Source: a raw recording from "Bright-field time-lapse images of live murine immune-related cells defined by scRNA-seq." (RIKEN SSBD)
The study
The depositors filmed single live mouse cells without labels, then isolated each one with an automated cell picker and assigned its type by single-cell RNA sequencing. One set covers three cell lines (T cell, leukemia, hematopoietic progenitor); the other covers primary blood CD4+ T, CD8+ T and B cells.

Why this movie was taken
It is one of many recordings that pair a cell's appearance with its sequenced type, and was not chosen for a particular event. The cell is typed as hematopoietic progenitor line; the three lines were probably imaged as a mixture (inferred from the file name). No treatment is recorded; medium, temperature and substrate are unknown. Bright field, Nikon Ti2-E, 20x objective, one focal plane, 30 frames 1 min apart (0 to 29 min). Grey level is optical contrast and depends on focus; there is no reporter. The field is 32 x 32 µm, enlarged 4x (0.08 µm per pixel as shown, 0.32 µm originally), with fixed contrast and no frames dropped or averaged. The crop appears re-centred on the cell each frame, so travel across the dish cannot be read.

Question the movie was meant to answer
What do the outline, size and internal texture of a cell of this type look like in bright field, and do they change over about half an hour?

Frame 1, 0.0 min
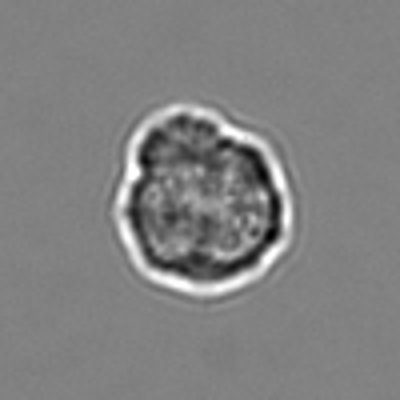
This is a single mouse haematopoietic progenitor-line cell, a self-renewing blood precursor that normally grows loosely attached or in suspension. Without strong adhesion, its outline depends mainly on the actomyosin cortex beneath the membrane, which pulls the cell round against internal pressure. Where the cortex weakens or detaches, cytoplasm can push out as a bleb; where actin polymerises locally, a protrusion forms. In such progenitors a large nucleus generally fills much of the cell, leaving a thin rim of cytoplasm with mitochondria and vesicles. The half-hour recording asks whether shape, size and texture are steady traits of this cell type or keep changing.

The cell is now polarised rather than round: a main body about 13 µm across carries one broad lobe, roughly 7 µm wide, set off by a notch on each side. The lobe contains mottled material, so cytoplasm has probably already filled it; a fresh bleb would usually look clearer. It could be a mature bleb, a pseudopod or a uropod-like rear, and one frame cannot say which. The continuous, sharp boundary suggests an intact membrane. Small ring-like bodies near the periphery are probably vesicles, but no nuclear edge can be identified confidently without a label.

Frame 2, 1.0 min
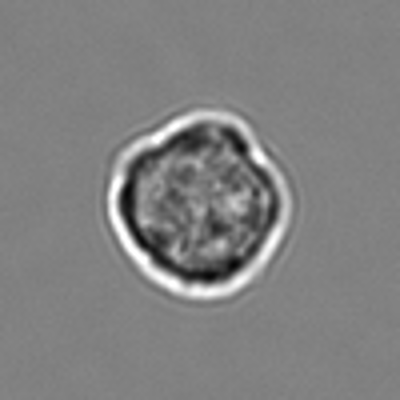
The cell is changing its outline within a single minute, either by remodelling its cortex or partly by turning as a whole. The broad lobe has become shallower, and the notches flanking it both sit roughly a tenth of a turn further around the cell with their spacing unchanged, while the flank behind the lobe has filled out into a smooth shoulder. Projected area changes by only a few per cent, so cytoplasm has probably been redistributed rather than gained or lost.

Whole-cell turning is the simplest way to carry both notches the same distance, but it would not flatten the lobe unless the cell also tilted. Alternatively, actomyosin reassembled beneath the old lobe and pulled it in while the neighbouring cortex yielded to internal pressure. In other rounded cells, a bulge can travel around the edge this way when its trailing side re-anchors as its leading side detaches, known as circus movement. The vesicles and mottling are rearranged, and no landmark can be followed across the minute to decide. Because the lobe flattened so quickly, a fixed uropod now looks less likely than a transient bleb or pseudopod.

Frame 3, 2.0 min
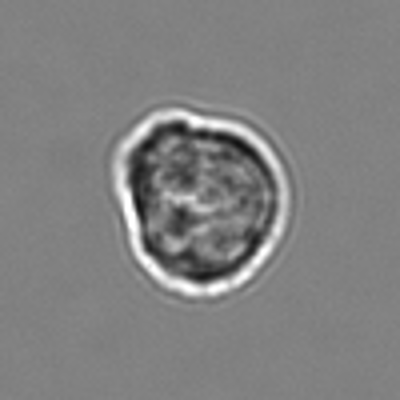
The progenitor has reversed the shift of its bulge, which now lies back past its starting place, so the cell is not passing one bulge steadily around its edge. The side that held the lobe a minute ago has been drawn in to a smooth, evenly curved flank, while a broader lobe has risen about a sixth of a turn back the other way. One of its borders is a short, sharp notch next to the drawn-in flank, the other a broad, shallow flattening. Probably cortex contracted over the old lobe while the cortex on its other side yielded.

The reversal weakens the circus-movement reading. In other cells a bleb expands within 10-30 s and retracts over 1-2 min (PMC4632591), so at one frame a minute this may be a new bulge replacing the old one. Whole-cell turning back is possible too, but the two borders shifted by different amounts. Projected area is nearly unchanged, so cytoplasm has probably been redistributed again. The interior has also rearranged into larger smooth patches with a central streak, probably organelles or a nucleus displaced by the moving cortex, or a tilt changing what is in focus. No nuclear edge is certain.

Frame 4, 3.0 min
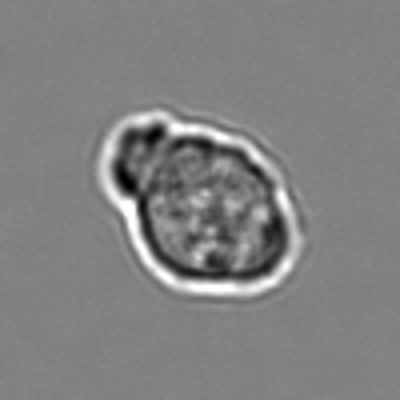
The progenitor has stopped shifting its bulge around its edge and is pushing it outward instead. The lobe stays in roughly the same sector but has become a rounder knob about 5 µm wide, pinched at its base by notches on both sides. The body behind it has lengthened along the lobe's axis, and the far end has a smaller shoulder. The once smoothly curved flank between them is now flattened and slightly scalloped, which would fit cortical contraction along that side driving cytoplasm toward both ends.

A faint arc crosses the lobe's base. It could be old cortex left where membrane detached, as at bleb necks in other cells, or simply the edge of the main body or nucleus. The knob contains less mottling than the body, favouring a bleb over an organelle-filled lobe, though tilt could contribute. After the reversal at 2 min, this pause leaves little support for steady circus movement. The central streak has given way to finer grains, so it was not a stable structure in this view.

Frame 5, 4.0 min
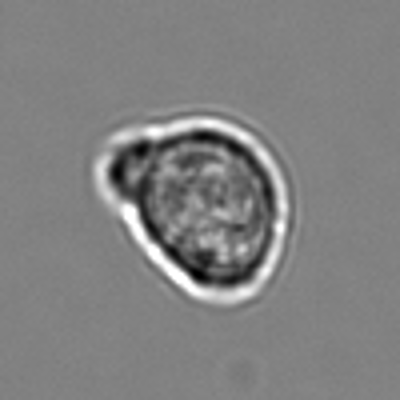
The progenitor is partly drawing in its knob and rounding up its main body. The knob stays in the same sector but has shrunk to about 4 µm wide and tapers to a blunt tip, with a shallower notch on one side. The scalloped flank has swelled into a smooth curve and the far shoulder has merged into it, while the opposite flank has straightened. Probably cortex has reassembled beneath the knob's membrane and is squeezing cytoplasm back, as in bleb retraction elsewhere, while tension eases along the formerly flattened flank. A tilting knob could also look smaller.

A dark body beside bright granules, near the end away from the knob, seems to persist. If it is the same structure, the cell turned little this minute, so cortical remodelling explains the change better than rotation. The body's dark rim now continues across the knob's base, fitting a retained cortex or a nucleus too large to enter. Curved lines inside the body's edge may mark the nuclear boundary, but bright-field fringes could produce them.

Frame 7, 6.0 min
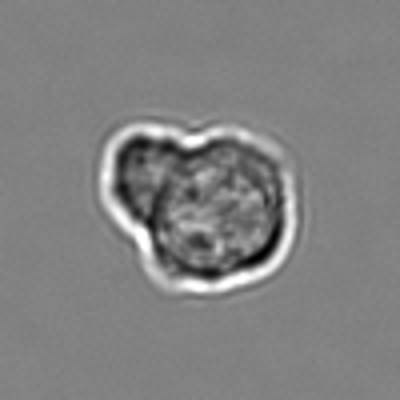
The progenitor has reversed its retraction and refilled the lobe, so the shrinkage at 4 min was a brief phase. By 5 min the knob had swelled again in the same sector, grains ran through its neck into the lobe, and a sharp notch cut in on one side. It is now about 7 µm wide, with a smoother edge. Probably cortical contraction elsewhere pushed cytoplasm and small organelles back through the neck, making a clear, fluid-filled bleb less likely than a cytoplasm-filled lobe.

An arc hidden at 5 min again separates lobe from body, as part of a rounded contour roughly 10 µm across. The cell outline pulls away from this contour at the lobe, at a small new shoulder beside it and along the opposite flank. That favours a large nucleus held back while cytoplasm shifts around it, over a retained cortex, though focus effects remain possible. The dark body seems to persist, perhaps a nucleolus or an overlying organelle, and argues against much whole-cell turning.

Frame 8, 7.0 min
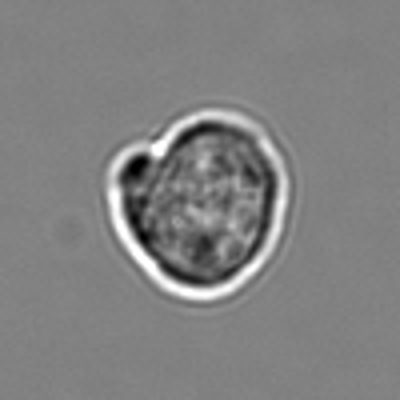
The progenitor is drawing most of its lobe back in, unevenly from side to side, and rounding into a compact oval about 13 µm long. The notch on one side of the lobe has sharpened and cuts in closer to the lobe, beside a body shoulder that has swelled. On the other side, the notch has gone and the lobe now runs into a smooth flank, leaving a knob about 3-4 µm wide that continues as a thin crescent along the body. Probably cortex has re-formed and is contracting at the sharp notch, while the opposite edge yields and cytoplasm spreads sideways beneath it. That would be a partial return of the travelling-bulge behaviour, though simple retraction with the old notch refilling fits too.

A faint arc still marks the lobe's base, but the rounded inner contour elsewhere can no longer be told from the cell edge. The inner grainy region is also oval, so a nucleus there may have deformed, or focus has changed; this weakens the nuclear reading. The dark body, roughly in place, again argues against much turning.

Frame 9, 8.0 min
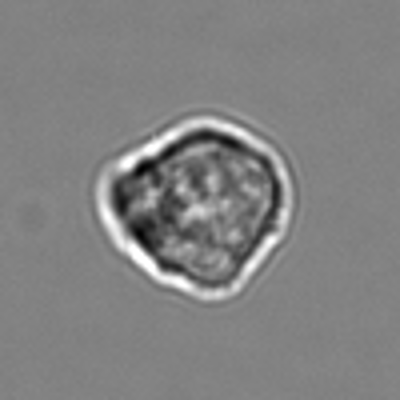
The progenitor has abandoned its rounded form and is contracting along several stretches of its edge at once. The oval has become a blunt-cornered polygon, with flattened flanks between a broad projection in the lobe's sector, a small new bulge at the far end of the neighbouring flank, and gentler corners elsewhere. Probably patches of actomyosin cortex are tightening while the corners yield to internal pressure. Overall size is similar, again favouring redistribution of cytoplasm.

The sharp notch has opened into a nearly straight flank, and the knob has merged into the broad projection, centred slightly farther from the old notch. That small shift fits some sideways travel, but the loss of the notch argues against a steadily maintained contractile furrow. Pale granules now occupy the projection and the arc at its base is no longer distinct, so organelles have probably moved in, though tilt or focus could contribute. The dark body can no longer be identified confidently, so it cannot rule out turning over this minute.

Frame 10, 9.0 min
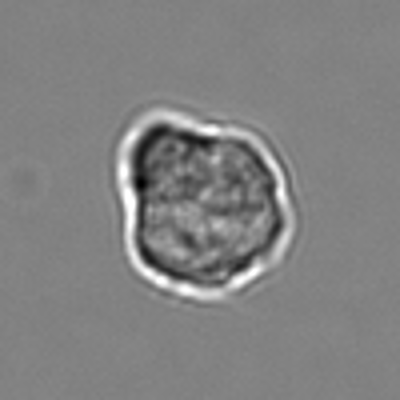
The progenitor has shifted its main projection about an eighth of a turn around its edge in one minute, returning to the large sideways moves of the first two minutes. The sector that held the projection is now drawn into a shallow concavity, while the previously flat flank beside it has swelled into a broad lobe about 8 µm wide, bounded ahead by a newly indented notch. Probably actomyosin cortex tightened on the trailing side while the neighbouring cortex yielded, so travelling-bulge behaviour seems to come in bouts.

Whole-cell turning could account for part of this, as several gentler corners could be matched by a similar shift, but it would not by itself create the new notch. The small bulge seen at 8 min is gone from its place, and another shoulder has appeared on the far side. Fine grains fill the lobe with no distinct arc at its base, again favouring cytoplasm with organelles over a clear bleb. The coarse pale granules have given way to finer mottling, through organelle movement or a focus change.

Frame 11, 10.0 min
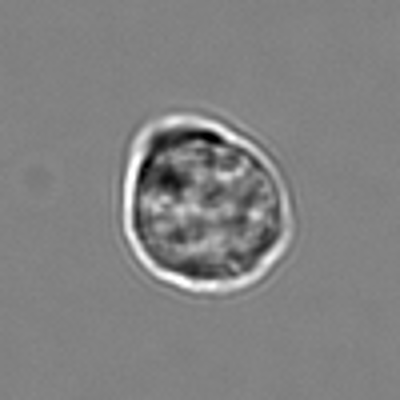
The progenitor is relaxing its contorted outline into a rounder, more compact form about 13 µm across, so the bout of large sideways moves at 9 min was brief. The concavity behind the lobe has filled out to a smooth flank, the notch ahead has softened to a slight flattening, and the lobe has sunk to a low cap, centred only slightly farther round. Probably cortical tension has become more even, letting cytoplasm spread back beneath the formerly indented flank.

The cap now contains a grain-free crescent 1-2 µm deep, outside a rounded, grainy interior. That could be clear cytoplasm from which organelles are excluded, either in a shallow bleb or beneath an actin-rich edge. A focus-dependent dark edge could exaggerate it. The lobe is therefore not always organelle-filled, as it seemed at 9 min.

A small bright granule near the edge opposite the cap probably persists close to its earlier place, arguing against much turning. Coarser pale patches and a dark spot near the cap have appeared, through organelle movement or altered focus; the spot cannot be matched to the earlier dark body.

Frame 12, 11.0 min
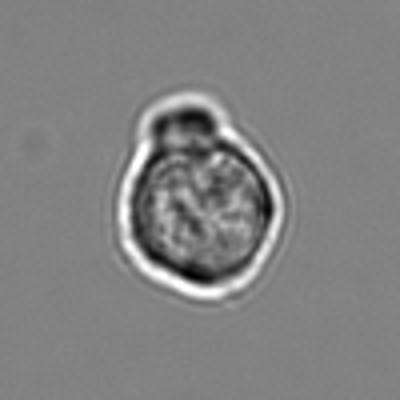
The progenitor is pushing cytoplasm out through a narrowed neck, turning its low, grain-free cap into a distinct knob about 6-7 µm wide and 3-4 µm tall within one minute. The knob rises in the cap's sector, and the body behind it has become slightly smaller and rounder, so cytoplasm has probably moved rather than been added. Probably cortex tightened on either side of the cap, where shallow indentations now mark the neck, while the cap's own cortex yielded or detached. The clear crescent at 10 min now looks like the start of this bulge, favouring a bleb; local actin-driven growth cannot be excluded.

The knob holds only smooth patches, while grains stay inside a rounded contour about 10 µm across that closes its base. Clear margin also lies at the opposite end and along one flank. This revives the idea of a large nucleus held back as cytoplasm shifts around it, though a retained cortex at the neck or a focus change could contribute.

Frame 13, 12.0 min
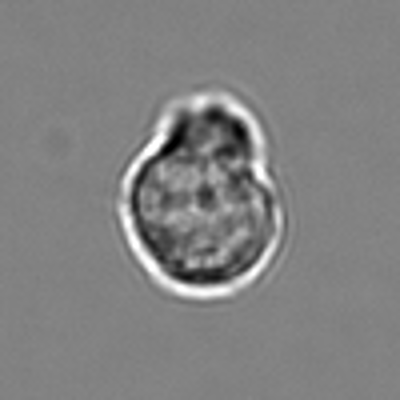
The progenitor is widening its knob sideways rather than drawing it in. The notch on one side has moved about a tenth of a turn farther around the body, while the opposite notch has shifted much less and become a sloping shoulder. The knob is now a lopsided lobe about 7-8 µm wide at its base. Such unequal movement is hard to explain by whole-cell turning alone; more probably cortex detached or yielded on the leading side while the trailing side was drawn in, a partial return of the travelling-bulge behaviour.

Mottled material now fills the lobe and the contour closing its base is broken up, so organelles have probably followed the clear cytoplasm within a minute. This weakens the case for a nucleus or retained cortex sealing the neck, though tilt or focus could contribute. Beyond the leading notch, a thin clear crescent lies outside an inner contour, perhaps cytoplasm beneath newly yielding cortex. The far end has rounded out, suggesting its tension has become more even.

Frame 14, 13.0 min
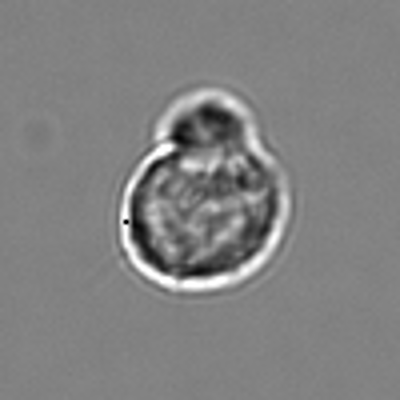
The progenitor has stopped spreading its lobe sideways and is pinching it back into a knob about 6-7 µm wide. The trailing side, a sloping shoulder a minute ago, now cuts in as a sharp notch. The leading notch has opened into a shallow slope as the flank beyond it swelled. Probably cortex tightened at the trailing base while the leading flank yielded, letting cytoplasm fill the body where the thin clear crescent had been. With total length nearly unchanged, this looks like redistribution, and the 12 min sideways spread did not continue as circus movement.

The knob stays in nearly the same sector, so little whole-cell turning is needed. Its softer edge, partly overlapped by the body's rim at the sharp notch, suggests it sits at a different height, so tilt may exaggerate the pinch. Pale material now lies just inside the neck, perhaps organelles gathered there. The central dark spot has gone, so it was not a lasting landmark in this focal plane.

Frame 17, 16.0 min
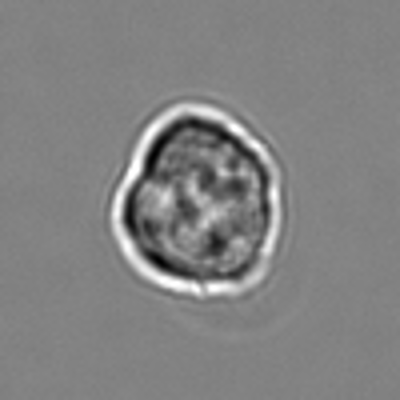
The progenitor first subdivided its bulge, then reabsorbed it into a broad dome. Through 14 min the knob held its sector and narrowed slightly, while a thin clear crescent opened beneath the leading flank. By 15 min a second, smaller bulge had risen on the knob's leading shoulder and a pointed corner had appeared farther along that flank, so cortex probably yielded at several spots while the knob's original edge was restrained.

During the last minute both small protrusions disappeared and the neck gave way to a dome about 10 µm wide, with one shallow indentation lower on the trailing side. Widening toward that side fits release of neck tension better than continued forward circus movement, though some turning could contribute.

At 15 min a contour again closed the base around a grainy interior, but it is now lost among coarser patches, so a nucleus, retained cortex and focus change all remain possible. A faint arc has appeared about 4 µm beyond the far end, where none was seen a minute ago. It lies well outside the edge fringe and does not run parallel to the body's margin, so it is probably a very thin or out-of-focus protrusion.

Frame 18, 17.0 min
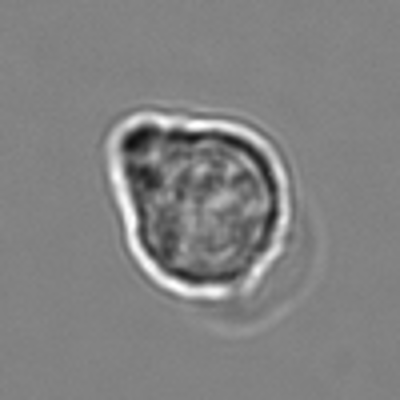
The progenitor is drawing in its broad dome and concentrating its main bulge into a blunt knob about 3-4 µm wide, roughly an eighth of a turn toward the former trailing side. Where the dome stood there is now a flatter flank, and the indented side has filled into a long slope, so cortex probably tightened over the old dome and yielded beside it. Turning in the same direction could contribute, but it would not alone narrow the dome to a knob.

At the opposite end, the arc is now clearer and bounds a pale, grain-free veil reaching about 4 µm beyond the body, and the body's edge beneath it has flattened. It is probably a thin or out-of-focus protrusion, either a clear bleb or an actin-supported sheet. With knob and veil at opposite ends, the cell resembles a polarised leukocyte, in which an actin-rich leading edge lies opposite a uropod (PMC2794375), but no marker here confirms a front or rear.

The coarse patches have given way to fine grains inside a rounded contour, again compatible with a nucleus, though focus may also have changed.

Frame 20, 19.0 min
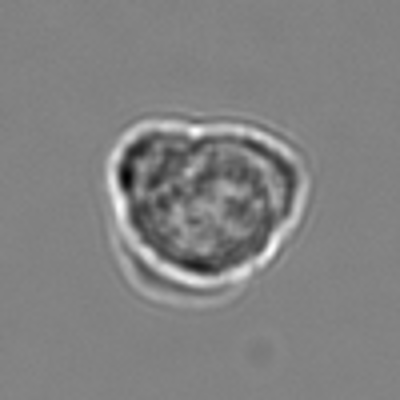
The progenitor has two kinds of protrusion at once: a cytoplasm-filled lobe and a clear veil, which has changed sector. At 18 min the veil stayed near its earlier site, still reaching about 3.5-4 µm, with a sharper arc. By 19 min it had gone from there, and a veil about 2 µm deep lies roughly a quarter turn around the body. It may be a bleb resealing on one side and spreading on the other, a new protrusion replacing the old, or an actin-supported sheet. Veil and lobe no longer lie opposite each other, so any front-rear axis is unsteady.

The knob broadened into a grain-filled lobe about 7 µm wide. A flank notch seen at 18 min is gone, and one now indents the lobe's other side. Cortical contraction may have switched sites, but a quarter turn of the whole cell could carry notch, veil and long axis together, and no internal landmark settles this. Clear cytoplasm now fills a shoulder outside the rounded, grainy interior, compatible with a nucleus lagging behind the cortex.

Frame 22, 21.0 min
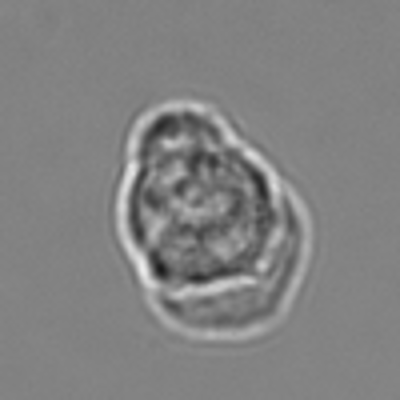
The progenitor is filling its clear veil into a broad protrusion, while keeping a separate cytoplasm-filled knob at the opposite end. By 20 min the veil had swung back to the flank it held at 18 min, as a thin crescent 1-1.5 µm deep, while the lobe narrowed to a blunt point and moved slightly the opposite way. Whole-cell turning alone cannot explain that. In the next minute the veil grew to about 4 µm deep, as deep as at first but now with a much stronger margin, stretching the cell to about 18-19 µm, and the point swelled into a knob with shallow notches.

Faint texture and a sharper margin suggest that the veil is thickening with cytoplasm. It could be a bleb, or an actin-supported front opposite a uropod-like knob, since that opposed arrangement has returned. The straight line at its base, interrupted at one corner, fits a retained cortex through which cytoplasm could enter, or just the edge of the thicker body above a thinner protrusion. The body's own edge contrast has also weakened, which would fit flattening or a focus change.

At 20 min clear cytoplasm again capped a rounded interior, compatible with a lagging nucleus; by 21 min pale granules occupied the knob.

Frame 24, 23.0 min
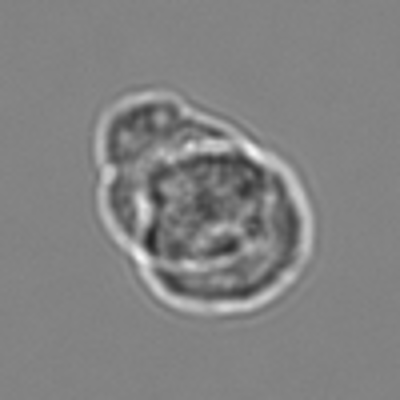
The progenitor is keeping both protrusions and pushing cytoplasm outward at both ends. At 22 min the knob was about 6 µm wide, with a sharp notch beside a swollen, granular shoulder, and the veil's margin was scalloped. That fits patchy cortex re-forming and tightening. By 23 min the margin was smooth and sharp, with mottled material inside. The veil remains 3-4 µm deep but has thickened along the neighbouring flank. The knob has broadened to about 9 µm with a second small bulge beside it, separated by a fine notch. Notches persist at the veil's ends and the long axis has swung by only about 20 degrees, so any whole-cell turning was modest.

A grainy core about 9-10 µm across now has a contour on most sides, with cytoplasm outside it. In places this contour is as strongly marked as the cell's own outer margin, and it continues the line already seen at the veil's base. That fits a thick central body standing above flattened protrusions at both ends better than the edge of a nucleus, although the nucleus probably lies within it. The projected area is now about 40% above that of the earlier compact cell and the edge contrast is roughly halved, both suggesting flattening, though defocus can also weaken edges; volume cannot be measured here.

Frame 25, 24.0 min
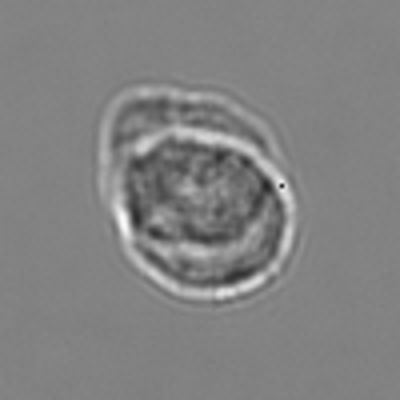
The progenitor is absorbing its older bleb into the main body while spreading the opposite knob into a broad cap. The former veil still forms a mottled crescent about 3-4 µm deep, but the notches at its ends have smoothed away and its margin now continues the body's outline. Probably new cortex beneath that membrane has joined the neighbouring cortex, making the bleb part of a body about 13-14 µm across.

The knob and its small neighbouring bulge have merged into a cap about 3 µm deep, reaching onto both flanks. Probably the membrane lost its hold there, letting cytoplasm spread sideways as the neck disappeared. Its softer margin suggests it is thin or at another height. Whole-cell turning would not explain one bulge widening while the other blends in.

The grainy core keeps a distinct edge beside the old bleb, compatible with a nucleus. Beneath the cap, however, its contour merges with the body's sharp edge, so retained cortex there remains equally possible.

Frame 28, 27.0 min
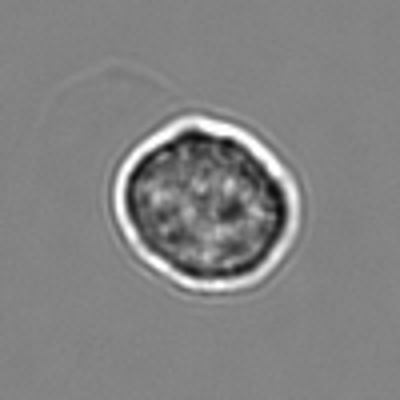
The progenitor is thinning its cap into a wide, nearly clear protrusion while the main body becomes compact, so its thick and thin ends have changed places since 21 min. The cap deepened from 3-4 µm to about 5 µm by 26 min, losing its mottling and sharp margin, and now only a faint arc remains 6-8 µm beyond the body. Probably cytoplasm and organelles moved back into the body, leaving a flattened sheet or emptied membrane; entry of water into a bleb could also dilute it. The arc's blunt peak suits a slack membrane or actin-supported sheet better than a taut bleb. It fades on one side, so rupture or separation from the cell cannot be excluded.

The body, about 12-13 µm across, has smoothed its outline and absorbed the old bleb. Its edge has regained the contrast it lost around 21-23 min and its projected area has fallen back to the early value, which fits a flattened cell rounding up again. This argues against wholesale leakage, though a focus change may enhance edge and texture. The grainy core's contour faded at 25 min and was lost by 26 min, so a nucleus still cannot be confirmed.

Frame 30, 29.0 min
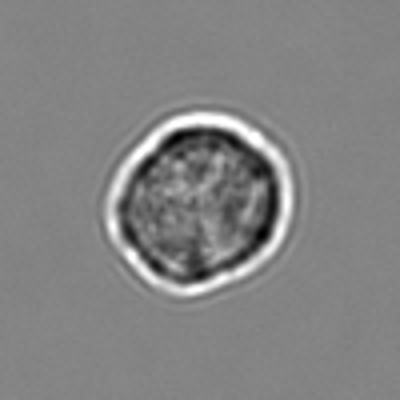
The progenitor ends the recording compact again, with its thin, clear protrusion no longer visible. At 28 min the arc was fainter, shorter and about 5-7 µm from the body, slightly nearer than before, and by 29 min it had gone. This fits a slack membrane or sheet being drawn back in, but detachment, rupture or loss of focus would look similar. The body keeps its strong edge, its texture and a diameter of about 13 µm, arguing against lysis. A thin protrusion would return too little volume to enlarge the body noticeably.

The cortex is still active: the flattened flanks and blunt corners at 28 min have rearranged into a rounded end, a blunt point opposite and a shallow indentation beside it, probably from patchy actomyosin tension. Coarse patches have become fine grains, so texture depends on organelle position or focus; no nuclear edge is certain. Over half an hour, then, compact body size recurs, while outline and texture change minute by minute.

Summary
This suspension-type progenitor probably sets its outline through a contractile actomyosin cortex working against internal pressure. Where the cortex tightens, the edge indents. Where it yields or detaches, cytoplasm bulges out, and new cortex can later pull the bulge in. No molecule is labelled, so this mechanism is inferred.

From 0 to 2 min a lobe shifted one way around the edge, then back past its start, and became a knob that shrank and refilled in place (3-6 min). It flattened by 7-8 min, and another sideways move followed at 9 min. After rounding up at 10 min, the cell pushed a clear cap into a knob (11 min), which granular material entered by 12 min. At 16 min a thin, clear veil appeared opposite the bulge. It changed sector at 19 min, swung back by 20 min and filled with cytoplasm by 21-23 min, when the cell reached 18-19 µm. That protrusion merged into the body by 24-25 min while the opposite knob spread into a cap and thinned into a faint arc by 27 min. The arc was gone at 29 min, leaving a compact cell.

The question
The movie answers partly. In bright field this cell has a sharp, continuous edge, a compact body about 12-13 µm across and a mottled, granular interior (0, 10 and 29 min). Its outline changes markedly within a minute: lobed at 0 and 6 min, knobbed at 11 min, veiled at 19 min and nearly round at 29 min. At 21-23 min projected area rises by about 40% and edge contrast falls by about half, then both recover, which suggests flattening and rounding up; focus could add to the contrast change, and volume cannot be measured. Texture alternates between fine grains and coarse patches, though focus and tilt may contribute, and no nuclear edge is certain. Three other recordings of this line differ: one cell is small (about 9 µm) and nearly round, one is elongated with a tail-like lobe in most frames, and one is compact like this. Outline and size in one recording therefore do not define the type.

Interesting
1. A granular knob and a clear veil lay at opposite ends (17-18 and 20-23 min), after which the thin and thick ends changed places (24-27 min). This may be an unstable front-rear axis that reverses, or blebs of different ages. I am confident both protrusions existed, but not of the veil's nature, and re-centring hides any travel. Membrane and F-actin live imaging in three dimensions, with Arp2/3 or myosin II inhibition, would separate these. Viability and annexin V dyes would test whether stress drives the activity.

2. Bulges moved sideways in short bouts (0-2, 9 and 17 min) and in both directions, and otherwise stayed nearly in one sector. This argues against a steadily circulating bleb; membrane-cortex attachment may fail at changing sites. Confidence is moderate, since whole-cell turning contributes an unknown share and one frame a minute may miss whole blebs. Faster imaging with surface beads and labelled ezrin or myosin would test it.

3. A grainy core about 9-10 µm across recurred inside a rounded contour (6, 11 and 19 min) as cytoplasm shifted around it. It may be a large nucleus that limits what enters protrusions. Confidence is low, because retained cortex or focus could mimic it, and the similar contour at 23 min looks more like the edge of a thick body above flattened protrusions. A live DNA dye with z-stacks would decide.

